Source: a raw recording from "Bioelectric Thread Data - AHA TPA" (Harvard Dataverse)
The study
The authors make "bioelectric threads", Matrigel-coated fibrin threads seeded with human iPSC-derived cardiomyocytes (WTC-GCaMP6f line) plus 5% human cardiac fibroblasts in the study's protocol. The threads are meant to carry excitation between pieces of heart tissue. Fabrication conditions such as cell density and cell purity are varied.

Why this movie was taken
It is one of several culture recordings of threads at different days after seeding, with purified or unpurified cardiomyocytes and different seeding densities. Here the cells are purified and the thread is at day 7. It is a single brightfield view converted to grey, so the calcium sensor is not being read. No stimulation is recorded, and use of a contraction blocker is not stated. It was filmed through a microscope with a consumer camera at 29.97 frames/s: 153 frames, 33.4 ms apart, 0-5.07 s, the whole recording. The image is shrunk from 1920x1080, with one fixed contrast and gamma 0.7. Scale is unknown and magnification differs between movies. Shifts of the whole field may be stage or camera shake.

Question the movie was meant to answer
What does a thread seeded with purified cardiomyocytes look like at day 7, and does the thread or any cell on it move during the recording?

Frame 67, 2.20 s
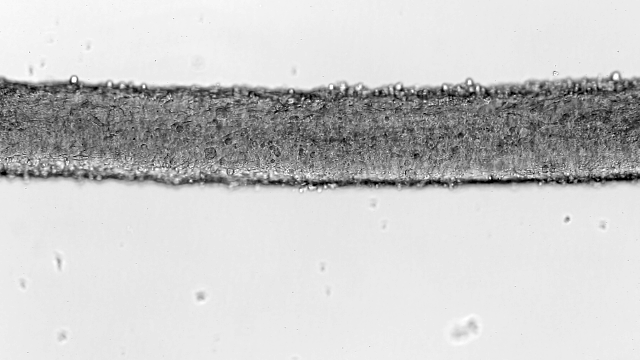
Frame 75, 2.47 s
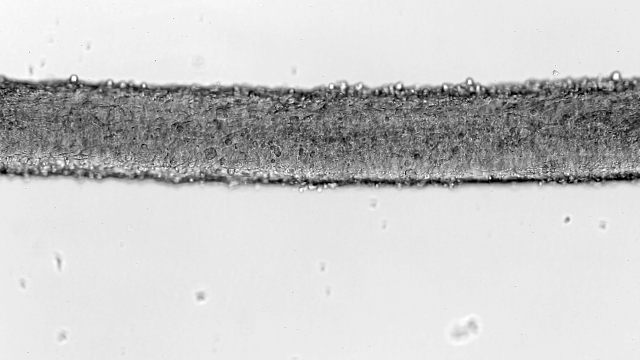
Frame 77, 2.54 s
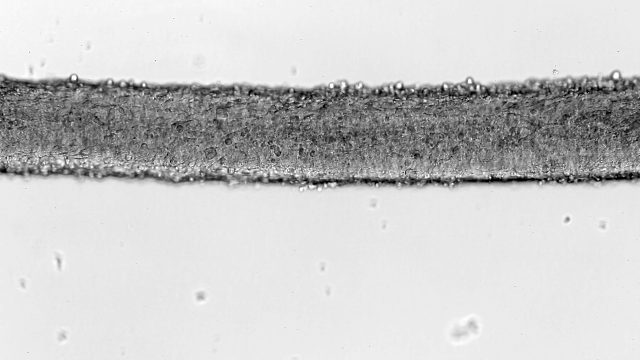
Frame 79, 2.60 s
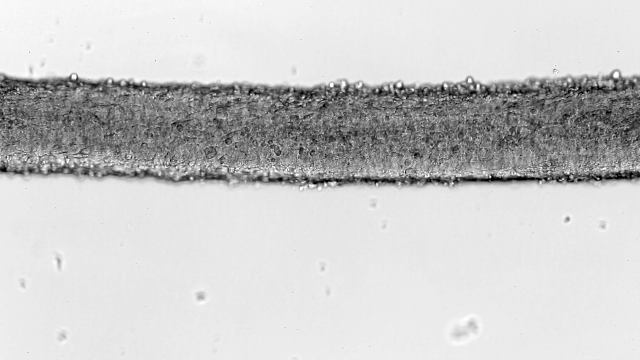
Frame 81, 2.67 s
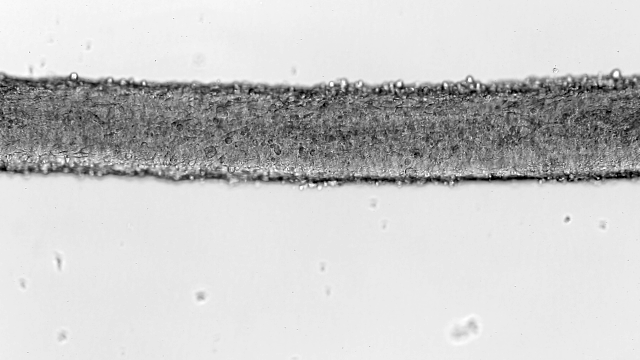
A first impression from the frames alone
One large two-phase sway of the thread between long still periods, with no measurable shortening in view. Frames: the thread is still for about 2.1 s. It shifts sideways by 1-2% of its width, reverses, and swings the other way by about 5-6% until 3.2-3.3 s. It is back by about 4-5 s, while most settled particles stay put. Knowledge: a single synchronous cardiomyocyte twitch is usually one rise and one fall lasting well under a second, and the final recovery here does not overshoot, so the first reversal is unlikely to be elastic rebound. Inference: the thread is loaded twice in opposite directions, either by contraction reaching different parts of it in turn or by an outside disturbance. The similar swings mentioned in the summary for other purified threads make a slow, stereotyped beat plausible. One event cannot show a rhythm.

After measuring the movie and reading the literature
Heart-cell threads sway both ways, cause untested
Three recordings of fibrin threads carrying purified human heart cells show a slow sideways swing one way and then the other while debris on the dish stays still; one thread repeats it almost exactly after 7.5 seconds, which makes a slow twitch the likely cause, but no test here proves that for the day-7 thread.

What caused the sway in the day-7 movie is not tested here: there is no calcium signal, blocker, cell-free thread or view of both ends. The one test of contraction that the pixels allow, shortening within view, is positive in 1 of 3 purified threads and negative in this one.

The sway itself is real. After two still seconds the thread shifts 1-2% of its width, reverses, swings 6-8% the other way and returns without lateral overshoot. Settled debris holds still, so the thread moved and not the stage. Whole recordings were analysed, and neither the fixed contrast nor downsizing could create motion against fixed debris.

The best evidence on cause comes from a sibling. At day 5, 2 of 2 events 7.47 s apart are nearly superimposable (r above 0.999; a quiet stretch gives 0.61). The visible stretch appears to shorten by 0.12-0.21% both times, once per event, between the two sideways extremes. That strain is uneven, and an out-of-plane tilt of about 3 degrees could mimic part of it. Day 3 gives one comparable swing. In all, 4 events in 3 of 5 movies are two-phase. The unpurified and high-density threads pulse regularly in other forms.

I infer, at about 85%, that a slow cardiomyocyte twitch drove the main event, with the working tissue outside the frame or acting off-axis. Against this: one event only; margins that strain in opposite senses, which means bending or roll and no net shortening; no shortening at day 3; a vibration-like jitter that reaches the free thread, with one burst overlapping the onset; and a day-3 particle that moves 0.37 s before the thread, unexplained. Bursts without swings, a swing with little jitter, and a suspended particle that lags the main thread weigh against an outside push.

The reader's two opposite loads are neither shown nor excluded. In the main movie translation is two-phase while tilt and curvature rise and fall once, which would suit a single contraction whose resultant changes direction. But tilt is two-phase at days 3 and 5, so this does not generalise. No travelling onset is resolved.

The record does not mention the sway and no source paper was found. The nearest paper opened, PMC6004416, already reports spontaneous, often off-axis contraction of stem-cell cardiomyocytes on fibrin microthreads at day 7. What is left as new is the two-way whole-thread trace, in three threads or culture days. It is a modest new case of known behaviour, with a practical caution: sideways motion in a cropped view is not a measure of contraction strength.

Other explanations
(a) Outside disturbance or fluid flow moving a slack thread, about 14% for the main event. For: only one event, no shortening in view, vibration reaches the thread and a jitter burst overlaps onset, and in day 3 one out-of-focus particle (p1) hardly follows the first swing and crosses +1 px 11 frames (0.37 s) before the thread, unexplained. Against: exact repeat at day 5; jitter bursts also occur without a swing (main frames 1-20, day 5 frames about 130-140) and day 3 swings with little jitter; pE lags the thread. (b) Stage or camera shift, under 1%: settled particles stay put. (c) Focus or tracking artefact of the sway, under 1%: threshold edges agree with tracking. The day-5 strain could in part be out-of-plane tilt: 2.8-3.7 deg would mimic it, and sharpness falls to 0.87-0.92 of rest in parts of the thread during the event without a clear end-to-end pattern; not excluded. (d) Within contraction: segments activated in turn against one twitch that bends, then pulls or rolls; not separable. All positions start within a frame or two. (e) Elastic rebound as cause of the first reversal: unlikely in the main movie, where the second swing is 4-5 times larger, but that ratio is about 2 at day 3 and below 1 at day 5, so it is no general argument.

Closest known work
PMC6004416 (opened in passages): human stem-cell cardiomyocytes on fibrin microthreads contract from day 7; 0.84 beats/s, 3.56% mean strain at 200x, conduction 3.69 cm/s at day 7, 27% of cells contracting within 20 degrees of the thread. Same: spontaneous, often off-axis contraction on fibrin threads. Differs: collagen IV or fibronectin coating, threads glued to washers, faster beats, high-magnification strain. Left as new: only the two-phase whole-thread displacement trace, not mentioned in the passages read. PMC10528042 (opened in passages): fibrin cylinders with iPSC-cardiomyocytes, beats counted from 1-min videos. PMC8828044 (not opened; seen): asymmetrically paced fibrin heart tissue, a lead for staggered activation.

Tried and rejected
Library phase correlation failed on an argument, replaced by gradient tracking. Local tracking of the high-density movie exceeds its capture range; silhouettes and frame energy were used. Travelling onset in the main thread: none resolved. Net shortening: none in main; none clear at day 3 (net margin strain -0.012%, two-phase). Single-phase tilt as a general sign of one contraction: rejected, it fails at days 3 and 5. Vibration as trigger: jitter does not track swings consistently across movies. Particle upTri rejected because the thread probably enters its box. The high-density interval, 15 samples every time, suggests unrecorded 1 Hz pacing (inference) and is not used as spontaneous rate. Excerpting: whole recordings were used (the high-density one every second frame). One global contrast, gamma and downsizing cannot move a thread against fixed debris; the crop hides both ends, so shortening elsewhere is invisible, and 2-D projection can turn roll or tilt into apparent strain. 5 s is too short for rhythm.

